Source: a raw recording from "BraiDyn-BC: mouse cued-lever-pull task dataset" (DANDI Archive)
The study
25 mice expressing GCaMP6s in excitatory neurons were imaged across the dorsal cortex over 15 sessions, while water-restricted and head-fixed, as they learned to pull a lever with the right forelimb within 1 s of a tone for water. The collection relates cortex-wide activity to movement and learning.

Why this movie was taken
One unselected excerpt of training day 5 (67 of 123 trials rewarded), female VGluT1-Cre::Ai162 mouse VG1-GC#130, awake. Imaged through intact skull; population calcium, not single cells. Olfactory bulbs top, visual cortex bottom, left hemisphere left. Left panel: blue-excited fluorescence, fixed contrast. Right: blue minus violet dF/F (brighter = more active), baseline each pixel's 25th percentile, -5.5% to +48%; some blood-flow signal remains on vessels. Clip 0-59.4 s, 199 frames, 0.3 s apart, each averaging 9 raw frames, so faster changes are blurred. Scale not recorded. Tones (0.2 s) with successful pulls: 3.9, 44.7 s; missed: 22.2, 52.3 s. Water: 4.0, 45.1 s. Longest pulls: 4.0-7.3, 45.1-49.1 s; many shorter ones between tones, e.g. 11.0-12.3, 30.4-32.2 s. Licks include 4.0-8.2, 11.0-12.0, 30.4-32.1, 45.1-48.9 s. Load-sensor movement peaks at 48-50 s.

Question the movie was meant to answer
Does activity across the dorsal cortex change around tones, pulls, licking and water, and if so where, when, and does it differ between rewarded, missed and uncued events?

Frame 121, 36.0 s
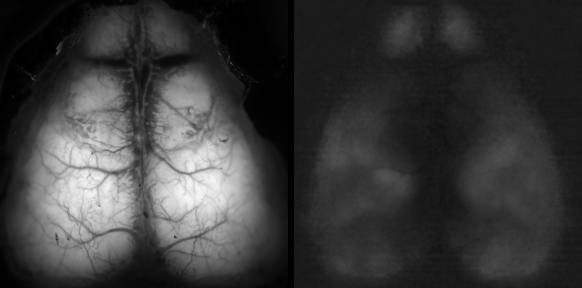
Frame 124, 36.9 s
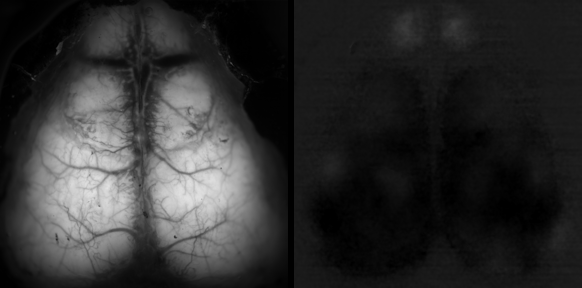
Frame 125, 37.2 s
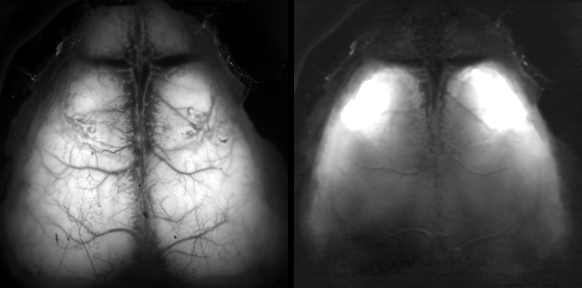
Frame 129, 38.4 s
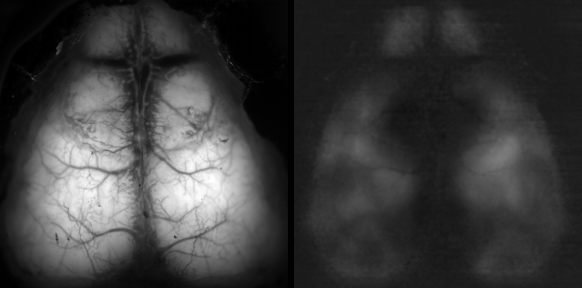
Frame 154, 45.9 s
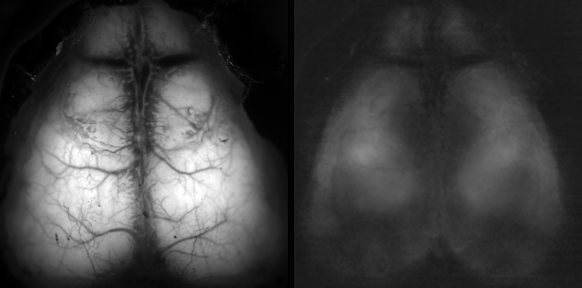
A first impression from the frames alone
Giant bilateral frontal discharge, several times larger than any movement response. Frames show lateral frontal cortex going from near baseline to the +48% display limit within one 0.3 s sample at 37.2 s. The notes measure about 60% in the uncorrected blue-excited fluorescence and 11% or less in lateral frontal cortex at earlier pulls. The event is almost mirror-symmetric, leaves visual cortex and the olfactory bulbs nearly out, and coincides with a brief uncued pull without licking. Established knowledge: large, brief, bilateral antero-lateral events in some other GCaMP6 lines were interictal-like [PMC5604087]. Inference: an aberrant discharge, or an extreme physiological volley, may have caused the pull rather than accompanied it. If common in this line, it would contaminate movement-related averages.

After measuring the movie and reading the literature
Giant brief flashes recur in one mouse's frontal cortex
In one of four mice, both sides of the lateral frontal cortex briefly lit up well beyond that mouse's ordinary movement responses four times in three one-minute clips, each time beside a lever pull, but whether this is abnormal activity or an extreme healthy burst cannot be told without electrical recordings.

What could not be tested comes first: with no electrical recording, 30 Hz frames or paw video, neither 'epileptiform' nor 'caused the pull' can be decided here. And the size gap seen in this mouse does not hold across mice.

The event itself is real. Soon after 37 s, with no tone, lick or water, the lateral frontal cortex of both hemispheres rose to about 60% above baseline within one 0.3 s sample and returned in about 1.2 s. An ROI taken from another day gives 61%, against at most 16% for the other pulls of that minute, under every baseline tried the event is at least 2.5 times the next peak. Motion, saturation and blood flow do not explain it. Averaging nine raw frames would blunt such a transient, not create it. Excerpting does matter for rates: three clips of one minute say little about how often it happens.

It recurs: 4 events in 3 clips, all in 1 of 4 mice: one on day 5, three on day 2, none on day 9. The day-2 events are 29-38% with nearly the same map (correlation 0.88-0.94) and the same brevity. All 4 lie beside a lever pull, but only 1 clearly precedes its pull, and the association weakens to chance level about 0.05 if a window of one second either side is allowed. Only 4 of 33 pulls in those two clips carry one. The load sensor was low around them, though its 2 s means could miss a twitch.

Against an abnormal origin, mouse #78 shows four brief, symmetric frontal flashes without recorded pulls at those times, overlapping the smallest day-2 event in size, and the main clip has visual and midline flashes at 14.7 and 24.0 s. The giant events may be the extreme of a family of synchronous bursts, healthy or not. I put an interictal-like discharge and a physiological volley at about 45% each.

In print, PMC5604087 describes optical events of this form, tied there to LFP spikes, in other GCaMP6 lines, at higher rates and without obvious behaviour. The dataset paper cites it and reports no sign of such activity; its Fig. S2 was not available, so its criterion is unknown. What is left as new is narrow: look-alike events in one VGluT1-Cre;Ai162 mouse. The first reader was right about the pixels and the resemblance, and could not see the recurrence on day 2; 'aberrant' is unproven. A 30 Hz prominence-width scan of all sessions would be the next step, and LFP the decisive one.

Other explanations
1. Extreme physiological synchronous volley (premotor burst, or rebound from quiet rest): about 45%. FOR: 4 of 4 events lie beside pulls; chance is 0.0008 for a window chosen after seeing them, 0.007 for +/-0.6 s, but 0.05 for +/-1 s, so the link is suggestive only. Brief flashes of other shapes are common: visual/midline at 14.7 and 24.0 s, frontal-lateral in #78, visual in resting #63. AGAINST: low load, the same map each time, no intermediate sizes in this mouse's lateral frontal ROI.
2. Ordinary pull response: about 5%. Short pulls at 18.5 and 28.1 s gave -0.8 and -0.1%, long rewarded ones 11-15%. Only 1 of 19 and 3 of 14 pulls carried an event.
3. Motion, illumination, splice, saturation, blood flow, or averaging artefact: about 2%. Nine-frame averaging can only lower and widen a transient; it cannot create one.
4. Cue, water or lick response: about 3%; none recorded at 37 s, though one day-2 event adjoins a lick (44.9 s).
The wider family of flashes could itself be aberrant across the line; not separable here.

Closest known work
PMC5604087 (opened) is nearest. Same: large brief bilateral antero-lateral events, often sparing visual cortex, judged by prominence and width, matched there to LFP spikes. Different: mostly Emx1-Cre;Ai93, rate >0.1 Hz, no obvious behaviour; Slc17a7-Cre;Camk2a-tTA;Ai93 1/5 mice, Slc17a7-Cre;Ai95 0/7; Ai162 is not in its incidence table. Left as new: similar-looking optical events in one VGluT1-Cre;Ai162 mouse, at low rate and beside pulls.
PMC12307678 (opened): same line and data; states absence.
PMC5550430 (opened in part): drug-induced interictal events in visual cortex, median 0.5 s, about 125% dF/F; the epileptiform events were typically accompanied by running. Different cause and area.
PMC13738511 (opened, abstract only): spontaneous cortex-wide modes and cue-evoked pulls; giant events not mentioned in the passage returned.
PMC9671502 (search abstract only, not opened): activity before self-initiated lever pulls.
PMC6086366 (tried as a lead for the reporter-line paper; not in the open collection).

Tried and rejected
Uniqueness of the event: rejected, 3 more on day 2. Motion, saturation, blood flow at onset, ROI and baseline choice: none explains it. Clean separation from all brief events: NOT upheld across mice. Repeat on day 9: not found; frontal ROI maximum 16.4%, best symmetric brief block prominence 21.7. Discharge-before-pull order: clear in 1 of 4; within uncertainty in the main event and day-2 frame 150; frame 87 fits poorly (relative error 0.41) though frame 86 already rises before its pull. Whether a frame's time is bin start or centre is unknown. Load values are 2 s means and cannot exclude a brief twitch. Earlier frontal ROI in other mice was not registered; repeated with midline-based symmetric search. Reporter-line paper not open; Ai162 searches returned only PMC5604087 as relevant.

